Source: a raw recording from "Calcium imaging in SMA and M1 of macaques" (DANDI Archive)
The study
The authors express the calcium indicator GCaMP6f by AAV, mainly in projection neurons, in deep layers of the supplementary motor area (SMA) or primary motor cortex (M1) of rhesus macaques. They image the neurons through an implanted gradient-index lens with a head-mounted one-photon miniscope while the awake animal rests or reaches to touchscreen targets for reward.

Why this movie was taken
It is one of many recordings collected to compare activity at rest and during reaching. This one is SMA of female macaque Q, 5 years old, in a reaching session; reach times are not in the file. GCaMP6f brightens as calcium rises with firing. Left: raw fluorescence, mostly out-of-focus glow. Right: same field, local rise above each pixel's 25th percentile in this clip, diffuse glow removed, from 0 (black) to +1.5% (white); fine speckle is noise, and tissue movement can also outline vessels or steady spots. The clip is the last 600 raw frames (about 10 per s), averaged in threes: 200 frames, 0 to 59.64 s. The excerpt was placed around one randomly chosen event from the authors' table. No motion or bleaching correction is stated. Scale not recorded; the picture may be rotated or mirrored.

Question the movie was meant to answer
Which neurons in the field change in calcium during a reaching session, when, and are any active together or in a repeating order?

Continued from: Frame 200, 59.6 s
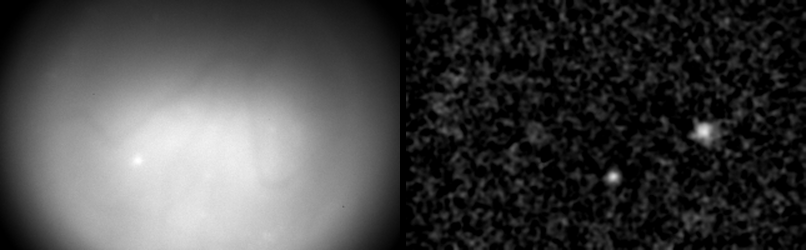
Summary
Deep SMA projection neurons admit calcium when they fire. GCaMP6f reports bursts as a fast rise, then a slower fall as pumps and exchangers clear calcium. Here a few neurons fire at any time against a mostly quiet field.

One distant neuron is the most active. It flickers from 0.9 s, bursts strongly between 6 and 15 s, is nearly silent from about 20 to 32 s, then fires at 32.7, 36.3, 39.6, 42.9, 46.8 and 49.5 s and more densely to about 57 s. A corner cell overlaps it from 9.6 s, but they diverge. Another cell on that side bursts at 33.9 and 53.4 s. The edge region holds at least two neurons, probably three: one active at 0 s and in a long transient from 27.3 s, a compact one at 13.5 and 16.8 s, and a broad one from 3.3, 34.8 and 55.7 s. Mid-field, a cell fires around 25 s, another at 44.1 s and again at 58.7 s, when it overlaps a third. An out-of-focus cell at the side rises near 8, 34.5 and 44.7 s.

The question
The movie answers this partly. About ten sources show convincing transients at the times above, and several fire again at the same place. Tissue shifts are small and explain little of the clearest signals. Some are active together: the distant and corner cells from 9.6 s, the compact edge cell and the corner cell's neighbour at 16.8 s, and two mid-field cells at 58.4 to 59.6 s. Each pairing is a single overlap; when one member fires again, its partner does not. Shared drive is therefore unproven. I saw no repeating order across cells. Nearby cells may blur together, movement or vessels confound weaker signals, and nothing can be tied to reaches.

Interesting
1. Transients differ in duration: the mid-field cell halves within about 0.6 s of its 44.1 s peak, while the edge cell takes about 2 s after 28 s. This could mean brief versus tapering firing, or several blurred cells summed. Confidence is moderate. Source extraction, deconvolution and reach alignment would test it.

2. From 32.7 to 49.5 s the distant neuron's six peaks come 2.7 to 3.9 s apart, after about 12 s of near-silence. It may be driven by repeated trials, or by an internal rhythm. The diffuse glow also swings about every 3 s, but this cell's onsets do not lock to it reliably. Confidence is low with so few cycles. Reach times and the full recording would test it.

3. The persistently bright compact source shows mostly lopsided rises with dark flanks. It may be a strongly expressing, perhaps unhealthy, cell; in cultured cortical neurons, GCaMP filling the nucleus accompanies damage (PMC5904127). I am fairly confident that movement shapes its flanks, but not that movement explains every slow rise, and not about cell health. Motion correction would test the first, and histology for nuclear GCaMP filling the last.

